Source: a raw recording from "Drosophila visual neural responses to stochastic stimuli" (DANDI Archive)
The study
The authors alter ion channel expression in single neuron types of the fly motion-detection circuit and image the direction-selective T4 (light edges) and T5 (dark edges) cells, to ask how input timing relates to speed tuning. Mi1 is one of the excitatory inputs to T4.

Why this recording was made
It is one of many, from flies with different manipulations and from genetic controls. This living female overexpresses the potassium channel slowpoke in Mi1. T4 and T5 carry GCaMP6f, brighter when calcium rises; two-photon imaging of the optic lobe, 930 nm excitation. Left: fluorescence, fixed contrast. Right: dF/F against each pixel's 25th percentile in the clip, -38.6% (black) to +416.4% (white). The clip covers 0 to 59.69 s, only raw frames 1-780 of 12762, four averaged per frame (195 frames), timed at a stated 13 Hz (the header's 3 Hz is taken as an error). Smoothed by 1 px, enlarged 2x; scale not recorded. Already motion-corrected, so black margins and jumps may occur; 15 raw frames were moved back. Stripes or uniform flicker are probably stray stimulus light. The session included sine-wave gratings, but what was shown during this clip is not stored. Nobody chose the clip for its content; it may be uneventful.

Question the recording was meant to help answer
How do T4 and T5 respond to visual motion when Mi1 is altered?

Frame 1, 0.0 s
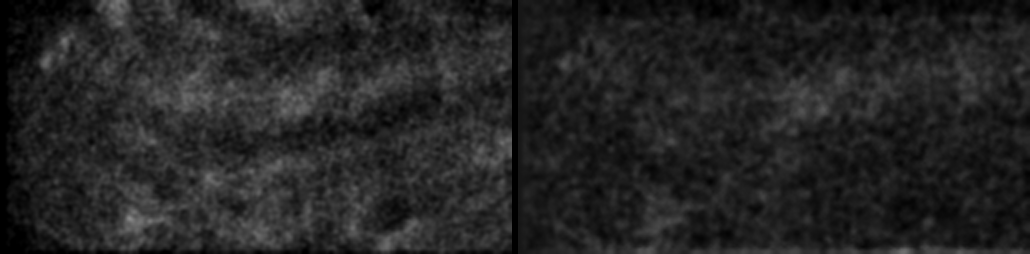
T4 and T5 neurons are the fly's first strongly direction-selective cells. From other work, T4 dendrites in medulla layer 10 combine differently timed inputs, including fast excitation from Mi1, to detect moving light edges. T5 dendrites in the lobula do the same for dark edges through a separate set of inputs. Both send axons to the lobula plate, where four layers each carry one preferred direction (PMC5582866). Slowpoke is a calcium-activated potassium channel, so extra copies in Mi1 would probably repolarize it sooner and shorten its signal to T4. That could shift T4's speed tuning, while T5, which lacks direct Mi1 drive, serves as a useful internal comparison.

At the start, the T4/T5 population looks mostly close to its resting calcium level: GCaMP6f is dim in two elongated bands separated by a darker strip, and dF/F is low almost everywhere. At one end the bands curve to a rounded tissue edge; at the other they run out of view. They are probably layered neurites, plausibly in the lobula plate, but the frame does not identify layers or separate T4 from T5. One stretch of the band on the side of the steadily bright clumps sits slightly above its own baseline, which could be weak activity, a decaying earlier response or noise. Without a stimulus record, it cannot be assigned to motion.

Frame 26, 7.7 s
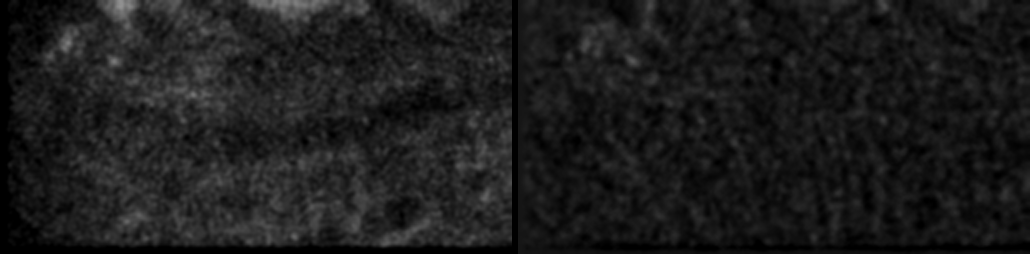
The T4/T5 population settles to rest, then a few small groups of neurites become briefly active. The early signal is broader than one stretch: mean dF/F across both bands rises to about 30% by 0.3 s and falls back to baseline by about 3.4 s. This fits a widespread, decaying calcium response better than noise, perhaps to the start of the recording or display. Calcium then stays near baseline until about 5 s.

At 6.2 to 6.5 s two compact patches near the rounded end of the bands rise in both fluorescence and dF/F while the rest stays quiet, so stray stimulus light is unlikely. One is back near baseline by 6.8 s, a fall quick even for GCaMP6f, so a small focus change may have helped. The other fades by about 7.4 s, and weak signal lingers around it at 7.7 s.

T4 and T5 are retinotopic, so such patches could be a few neighbouring columns driven by a local contrast change, or spontaneous activity. A wide-field grating would probably recruit longer stretches of a layer. Nothing here isolates an effect of Mi1 slowpoke.

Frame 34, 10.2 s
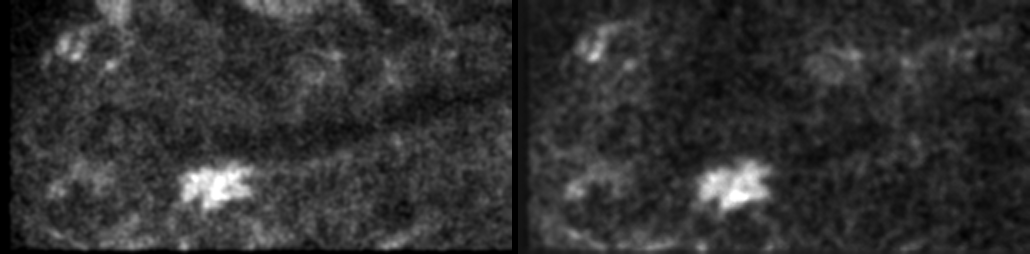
A synchronized burst of calcium now runs through several separate groups of T4/T5 neurites, much stronger than the activity near 6.5 s. The population stays near rest until about 9.2 s, when neurites along one margin brighten faintly. By 9.8 s a compact, lobed cluster beside the dark strip has risen from baseline, and by 10.2 s its brightest part nears the top of the dF/F scale, roughly a fourfold rise. Its outline hardly changes as it brightens, so the same neurites, probably axon terminals of one or a few neighbouring cells, are accumulating calcium.

The group that flickered earlier near the end of the bands activates again, and a weaker patch appears across the strip, while the margin signal is already easing. Such near-simultaneous recruitment suggests shared visual drive, with local differences in timing from retinotopy or direction preference. Spontaneous activity remains possible, and tissue movement may add to the margin signal. Whether Mi1-driven T4 cells contribute cannot be told here.

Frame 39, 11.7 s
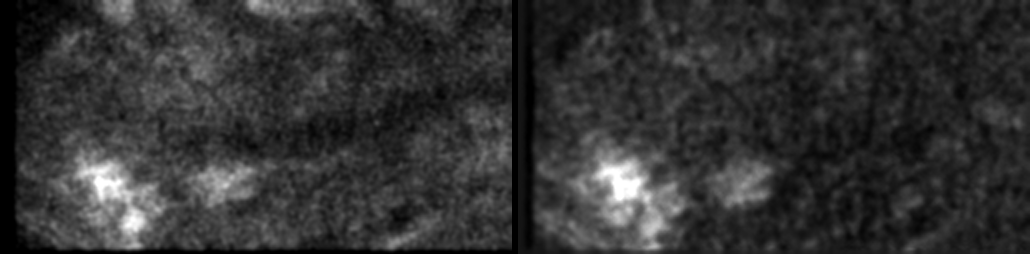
The T4/T5 burst dies away in place while a separate calcium event begins at the rounded end of the bands. The lobed cluster peaks near 10.5 s, when fine processes leading off it become visible, then falls to well under half its peak by 11.4 s with its outline unchanged. This fits calcium being cleared, with GCaMP6f lagging somewhat. From 10.5 to 11.1 s a faint patch glows directly opposite it across the dark strip. This may be neurites of the same column in another layer, or part of the same cells.

As the cluster fades, neurites along the rounded tissue edge rise at 11.4 s on both sides of the strip. By 11.7 s a main-band group there nears the top of the dF/F scale, its active area spreading along the band by more than the small tissue shift explains. Neurites between this group and the cluster stay much dimmer, so the cluster did not hand its activity on.

A first stimulus that drove several sites at once, then a second whose effect enters at the edge of the retinotopic map, would fit. Independent spontaneous bursts remain possible, and an Mi1 contribution stays unresolved.

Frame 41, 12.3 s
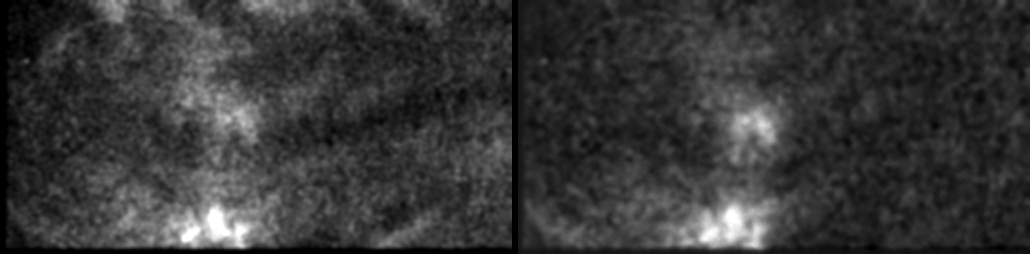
The new calcium event leaves the rounded end and travels along the main T4/T5 band, while neurites across the dark strip are recruited too. The group that neared the top of the dF/F scale at 11.7 s falls to about a fifth of its peak in 0.6 s, as successive neighbours light up. The tissue shifts slightly the opposite way, so sideways drift cannot explain this sweep, though a change of focal depth could contribute.

The sweep runs deeper in the band, farther from the strip, than the first cluster, whose own site carries only a modest signal as the front passes. So the two events probably use different sets of terminals rather than one activity turning back.

Across the strip, a diffuse column of neurites brightens at 12.0 s and narrows by 12.3 s to a compact patch roughly opposite the active group. This pairing strengthens the idea that matching retinotopic positions are driven together.

One edge or feature crossing the columns in a single direction fits, as could eye or retinal movement. Coordinated recruitment makes independent spontaneous bursts less likely, but T4, T5 and any Mi1 effect remain inseparable.

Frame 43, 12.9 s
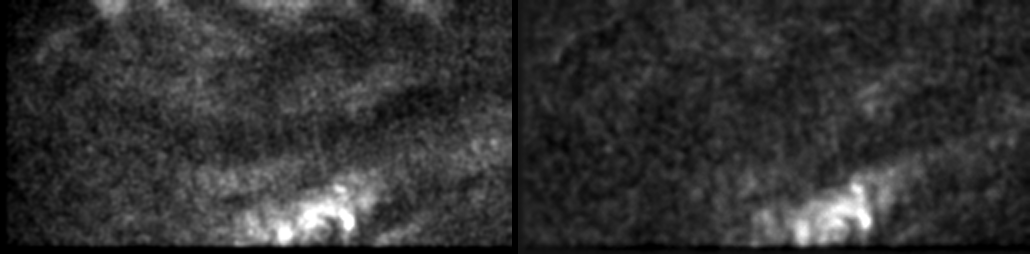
The calcium activity keeps travelling along the T4/T5 band in the same direction, passing to new neurites rather than staying in one cluster. By 12.6 s the group that was brightest at 12.3 s has faded, while a broader, dimmer stretch beside it is active. By 12.9 s neurites still farther along near the top of the dF/F scale, with weak signal extending ahead of them. Stable neighbouring landmarks argue against sideways drift.

Across the dark strip, the compact patch falls almost to baseline within 0.3 s, and a fainter patch appears farther along by 12.9 s, again roughly opposite the leading group. This parallel shift strengthens the case for retinotopically matched layers sharing a drive, probably an edge or feature crossing neighbouring columns, or retinal image motion from the fly itself. The patch's fall is quick even for GCaMP6f, so a small focus change may contribute. Edge polarity, and thus T4 versus T5, remains unknown.

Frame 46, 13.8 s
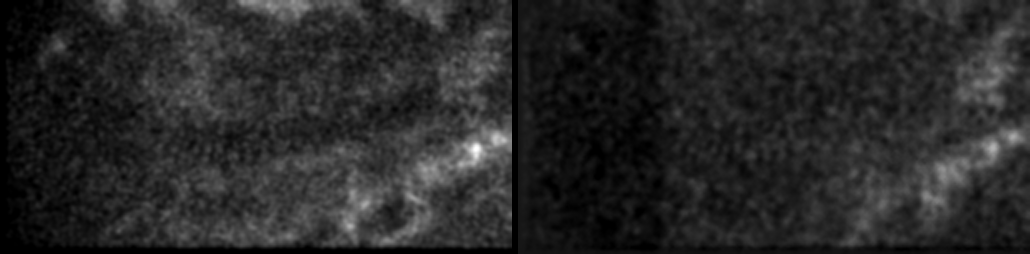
The wave of calcium nears the end of its run along the T4/T5 band, each group of neurites switching on in turn and clearing soon after. At 13.2 s a compact cluster saturates the dF/F scale. By 13.5 s it is fading as neurites bordering an unlabelled gap, perhaps a trachea, become active, and by 13.8 s the signal has reached the open end, where the band runs out of view, with the earlier groups near baseline. Across the dark strip, a weaker patch advances in step, lying slightly nearer the open end, and broadens by 13.8 s.

This steady progress strengthens the case for one edge or image feature crossing the retinotopic map. A Mi1-driver control fly and two other Mi1-slowpoke flies show a matching sweep within about 1 s of the same recording time, so a common stimulus is far likelier than the fly's own movement or spontaneous firing.

Throughout mid-band the front keeps to the half of the band farther from the strip, as expected if one direction-preferring layer carries it. In other work, lobula plate layers 1 and 2, and 3 and 4, prefer opposite directions (PMC5582866).

A straight-edged dimming far from the active neurites at 13.8 s is a motion-correction edge, not inhibition. Edge polarity and Mi1's contribution remain unknown.

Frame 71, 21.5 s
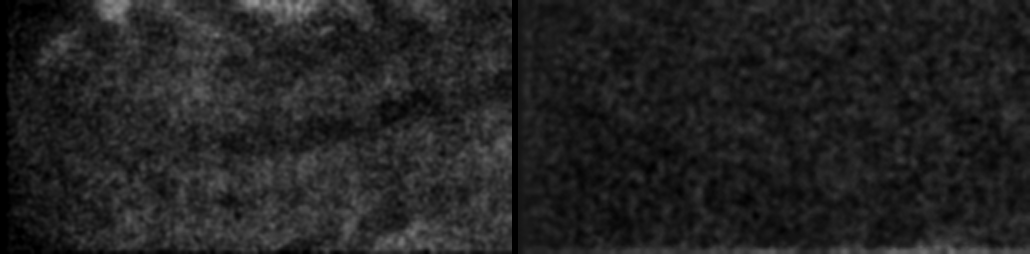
The T4/T5 population returns to rest after a last round of weaker activity that stays in place. The wave has mostly cleared by 15.1 s. From about 16.3 s calcium rises modestly again at the open end, alongside a thin process near the rounded end and a small mid-band patch. By 16.6 s this patch is a branched group of neurites, whose fine arbors stand out from resting neighbours, with a diffuse rise opposite them across the strip. The open end eases by 17.8 s, while the branched group keeps its outline and stays active until about 18.5 s. Only faint spots remain at 19.1 s, and the band is quiet through 21.5 s.

No front travels between these groups, so another edge crossing the map is unlikely. A local or stationary change, such as the display resetting after an edge, could drive chosen columns for the roughly 2 s seen here; spontaneous firing remains possible. The quiet suggests the drive ended, or that nothing effective was changing; neither can be tied to Mi1.

The raised lower edge late on is probably tissue displacement.

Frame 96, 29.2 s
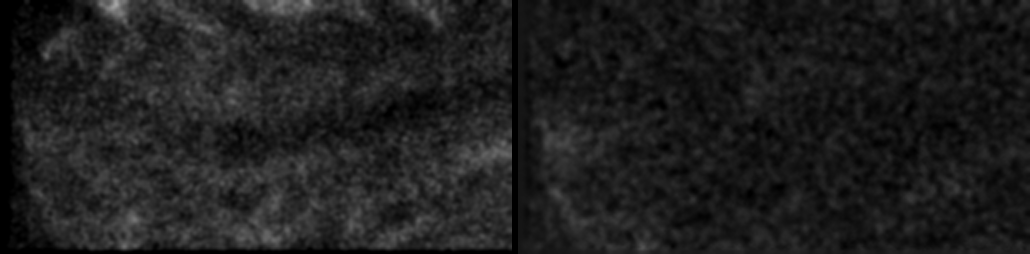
A second calcium wave sweeps along the T4/T5 band in the same direction as the first. Neurites at the open end become active from 21.8 s and a compact spot there persists to about 25.2 s. Meanwhile, at 23.4 s, neurites at the rounded tissue edge light up. The front then moves along the main band: a lobed cluster by 24.0 s, mid-band neurites by 24.6 to 24.9 s, and the open end by 25.8 to 26.2 s, each group clearing as the next rises. Landmarks shift far less than the front does.

As in the first wave, the front runs in the half of the band farther from the strip, so the same direction-preferring layer is probably driven again. It is weaker, and only faint patches appear across the strip. A second edge moving the same way, perhaps of the other polarity, would fit; a control fly shows this sweep too, about 1 s earlier. The earlier spot at the open end does not travel and may be separate local drive.

Most calcium clears by 26.8 s. Neurites near the open end rise again, weakly and in place, at 27.1 to 28.0 s, and little remains by 29.2 s except along the tissue margin. Nothing separates T4 from T5 or reveals Mi1's effect.

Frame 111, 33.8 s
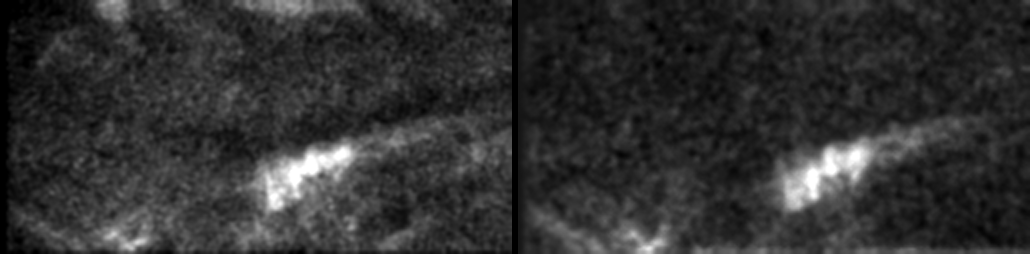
The T4/T5 population leaves a near-resting pause and starts a strong calcium wave that runs the opposite way to the two earlier ones. Only faint, brief patches appear from 30.2 to 31.4 s, and the band is quiet at 32.3 s. At 32.6 to 32.9 s neurites at the open end become active on both sides of the dark strip. By 33.2 s neurites bordering the strip are active farther in, with a weaker group deeper in the band. At 33.8 s that first stretch is only a dim trail, while neighbours nearer the rounded end are near the top of the dF/F scale as a row of adjoining lobes, probably terminals of neighbouring columns.

The front now follows the strip's border, whereas the waves at 11 to 14 and 23 to 26 s ran deeper in the same band. Reversed direction in an adjacent depth is what neighbouring lobula plate layers with opposite preferences would produce (layers 1 and 2, or 3 and 4; PMC5582866). An edge crossing the map in reverse fits best. Little remains active across the strip at 33.8 s, although it had responded at 32.9 s.

A separate signal near the tissue margin is also bright, although displacement raises the adjacent edge. T4, T5 and Mi1's effect remain inseparable.

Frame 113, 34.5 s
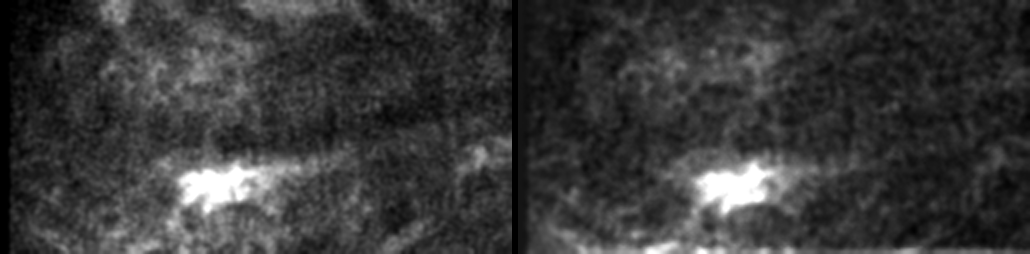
The wave of calcium keeps moving along the T4/T5 band toward the rounded end, recruiting new neurites ahead while those behind clear. At 34.2 s the dim leading lobes of 33.8 s are among the brightest, with new neurites active beyond them. By 34.5 s the next group, at the site of the lobed cluster of 10.2 s, forms a solid patch that saturates the dF/F scale, and the first lobes are nearly back to baseline. Landmarks shift only slightly, and against the wave, so drift cannot explain this advance. Clearance within about 0.6 s suggests each column is driven only briefly, as a passing edge would do.

Across the strip, calcium rises diffusely and modestly by 34.5 s, roughly opposite the active group, so neurites there are again driven at about matching positions. A small focus change could also contribute.

The margin patch gives way to a signal hugging the image edge, so displacement now seems a likelier source for much of it. Saturation hides the peak, and Mi1's role remains unresolved.

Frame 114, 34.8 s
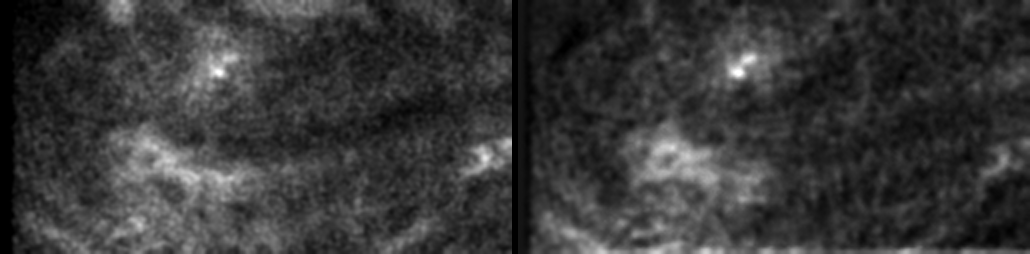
The calcium wave moves on along the T4/T5 band, but more weakly, while neurites across the dark strip become the brightest site. The group that saturated the dF/F scale at 34.5 s has dropped to well under half, and neurites farther toward the rounded end now show a broad, moderate rise around a small unlabelled gap. Landmarks shift slightly the opposite way, so drift does not explain the advance. Such a steep fall within 0.3 s is quick even for GCaMP6f, so a small focus change may add to brief drive ending.

Across the strip, the diffuse rise gives way to a compact patch, as at 12.0 to 12.3 s. It lies opposite the group that has just cleared, toward the open end, and so trails the front. In the first wave, which ran the other way, the patch across the strip lay on that same side and so led slightly. A lag alone would have made it trail both times, so columns probably cross the strip obliquely, with at most a short delay.

Neurites at the open end also brighten modestly, possibly a separate site. Edge polarity and Mi1's role remain unknown.

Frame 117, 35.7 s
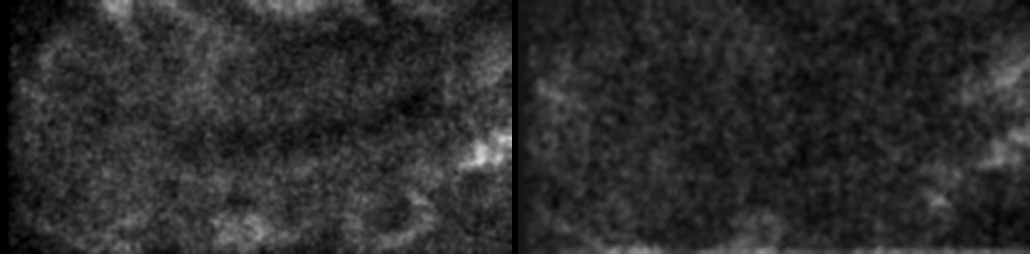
The calcium wave reaches the rounded end of the T4/T5 band and dies out, while neurites at the open end become the main active site. At 35.1 s the front has moved on to neurites spanning much of the band's depth, the stretch behind it has cleared, and the patch across the strip fades roughly in place. The tissue again shifts against the wave. By 35.4 s only a diffuse rise remains, and by 35.7 s little more than a faint trace at the extreme end, as expected if an edge had left the columns in view. New outlines appear near the tissue margin meanwhile, so a focus change may exaggerate this fast fall.

The open-end site noted at 34.8 s persists, and by 35.4 s neurites beside the strip's other border there are active too. A following edge may be entering, or neurites at this end may be driven locally, though tissue displacement could contribute. Mi1's role remains unresolved.

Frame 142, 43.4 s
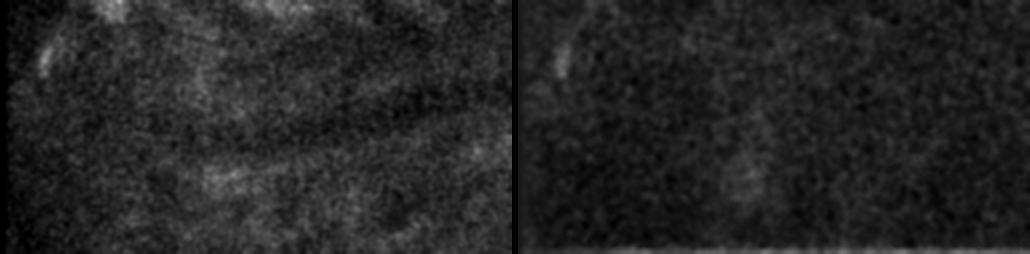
The T4/T5 population winds down from travelling activity to weak, stationary local activity. Neurites at the open end stay active through 37.2 s, shrink toward the edge of view by 38.2 s and are quiet by 39.4 s. No wave advances from them, so a following edge is unlikely; sustained local drive fits better.

A branching column of mid-band neurites becomes active at 37.8 to 38.2 s, with a diffuse rise opposite it across the strip, again suggesting matched retinotopic positions. It drops to about half by 39.4 s but stays above baseline, fluctuating with much the same outline, until about 41.2 s. The outline resembles the branched group of 16.6 to 18.5 s, so the same neurites were probably driven again, this time for over 3 s. Such long activity without travel suggests a standing or slowly changing local drive, though shifting focus may add to the fluctuations.

At 43.1 to 43.4 s a faint mid-band patch and a thin process near the rounded end brighten briefly. Whether Mi1 contributes is unknown.

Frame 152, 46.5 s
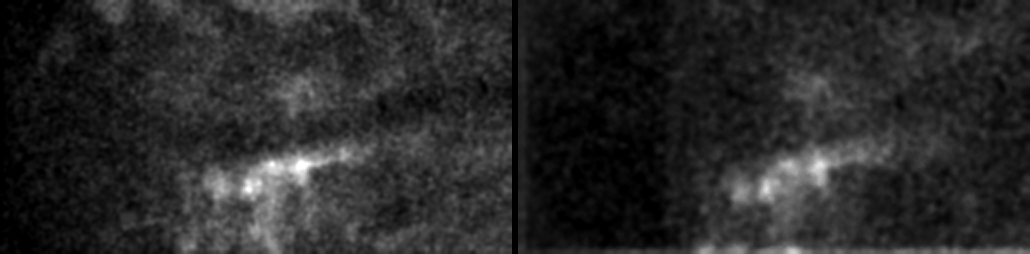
After about a second at rest, the T4/T5 population starts another strong calcium wave, again running from the open end toward the rounded end. By 44.0 s the leftover local signals have gone. At 44.9 s neurites at the edge of view become active beside the strip, and by 45.5 s a main-band group bordering it is rising. At 45.8 s this group is strong and a row of neurites across the strip is active too. Thin parallel processes running deep into the band light up ahead of the front, probably axons or their branches supplying the next columns, though tissue motion at this moment may distort them.

By 46.5 s a row of adjoining lobes farther toward the rounded end is active and the earlier stretch is dim. Across the strip only a weak patch remains, slightly behind the lobes.

The direction and the path along the strip's border match the wave at 33 to 35 s, and both are opposite to those at 11 to 14 and 23 to 26 s. The same layer is thus probably driven by a second edge moving this way. A large motion correction coincides with onset, but nearby landmarks move far less than the front, so drift cannot explain it. Mi1's contribution remains unknown.

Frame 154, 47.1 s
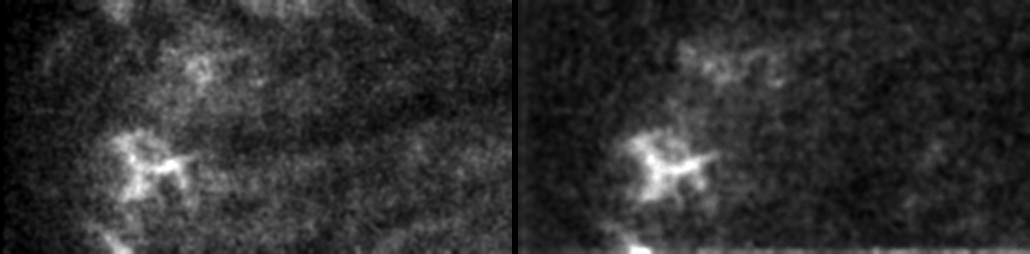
The calcium wave nears the rounded end of the T4/T5 band, each group of neurites clearing as the next is recruited. By 46.8 s the row of lobes has faded to a trail, while a rounded lobe and a thick oblique process beside it are strongly active. By 47.1 s these give way to a branched cluster near the top of the dF/F scale, probably overlapping terminals of a few neighbouring columns. A process at the tissue margin below is also bright and may be an axon or branch supplying them, though displacement inflates dF/F there.

Across the strip, a weaker patch breaks up and re-forms farther along in the same direction, again as if matched retinotopic positions share a drive. Landmarks do not move with the wave.

This is the fourth sweep and the second in this direction: two ran toward the open end about 12 s apart, and now two toward the rounded end, also about 12 s apart, each lasting roughly 2.5 to 3 s. A control fly shows the same order within about 1 s of these times. A programmed stimulus is therefore much likelier than spontaneous firing or fly movement. The later sweep of each pair is weaker, perhaps because the edge polarity differs. Mi1's contribution remains unknown.

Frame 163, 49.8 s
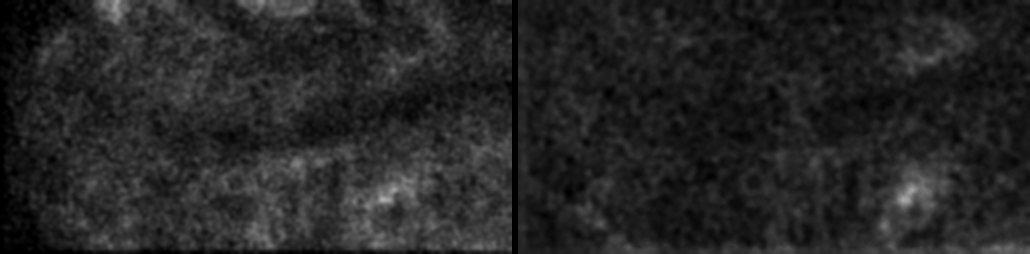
The calcium wave ends at the rounded end of the T4/T5 band, and a weaker, local response starts nearer the open end. By 47.4 s the branched cluster has dropped to a dim arch, while a new patch beyond it, near the end of the dark strip, becomes active. The cluster then fades slowly, leaving a trace until about 48.9 s. That tail fits calcium clearance and GCaMP6f decay. The altered outline during the initial drop suggests a small focus change exaggerated it.

At 48.9 s a thin process and a small spot at its tip rise in calcium, probably an axon branch and its terminal. The spot brightens by 49.2 s and is a broader patch by 49.8 s, as the process fades. Neurites across the strip rise with it, again fitting matched retinotopic positions. Mid-band neurites rise only faintly.

This site stays where it began, so local or weak drive fits better than another sweep so far. It lies close to the group that reactivated in place at 27.1 to 28.0 s, also after the second sweep of a pair, so the same columns may have been driven by the same part of a stimulus. Mi1's contribution remains unknown.

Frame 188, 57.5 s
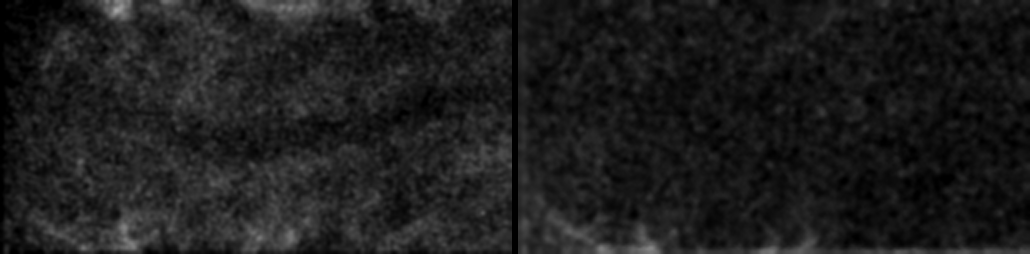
The T4/T5 population falls back to rest, and the local response of 49.8 s ends without becoming another sweep. The main-band site holds a fairly steady calcium level until about 50.8 s. By 51.1 s the neurites across the strip are back near baseline, while this site is weaker and has become a ragged arc. Neighbouring terminals were probably recruited as the first ones cleared, though a small focus change could also redraw the outline. The site is quiet by about 52 s. About 2 s of activity in one place points to local drive of a few columns, not an edge crossing the map.

From about 52 to 56 s a thin line along the rounded tissue margin is faintly visible, and at 57.5 s processes along the lower margin brighten while the band's interior stays quiet. Landmarks hold their place at 57.5 s, so sideways displacement explains this poorly; a focus change or a real calcium rise in processes entering the band would fit.

The rest of the band stays near baseline, so effective motion drive was probably absent. This is not evidence that Mi1 slowpoke suppresses T4.

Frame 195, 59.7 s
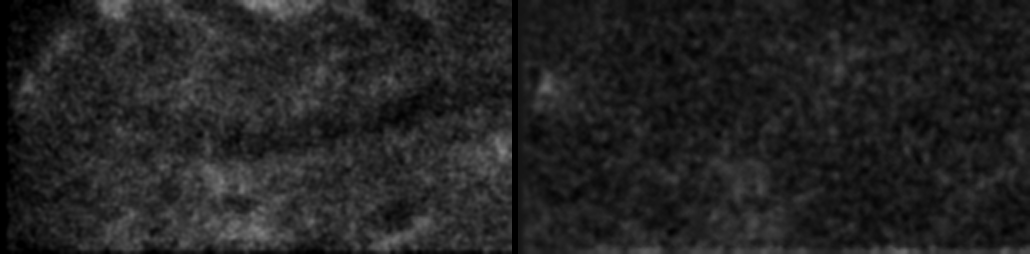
The T4/T5 population ends the clip with a brief burst at several separate sites that repeats, more weakly, the pattern of 9.8 to 10.8 s. A thin process and compact spot at the tissue margin strengthen by 58.2 s in both fluorescence and dF/F with landmarks steady, and the spot stays bright while interior neurites become active, so a real calcium rise probably contributes. Margin processes also brightened just before the 10 s burst.

By 58.5 s weak groups are active along both sides of the dark strip, with a small separate spot near the rounded end. At 58.8 to 59.1 s one main-band group bordering the strip is strongest, at the place the lobed cluster occupied at 10.2 s, then fades to a weak trace by 59.7 s without moving. It is probably terminals of the same few columns driven together again. Across the strip, a patch toward the open end also recurs.

The same sites responding about 48.5 s apart argue for a repeated stimulus and against independent spontaneous bursts; a control fly also repeats its own 10 s pattern now. A stimulus sequence may be starting over. It drives separate sites almost at once, unlike the sweeps, and its peak is less than half the earlier one. No measure here reveals Mi1 slowpoke's effect.

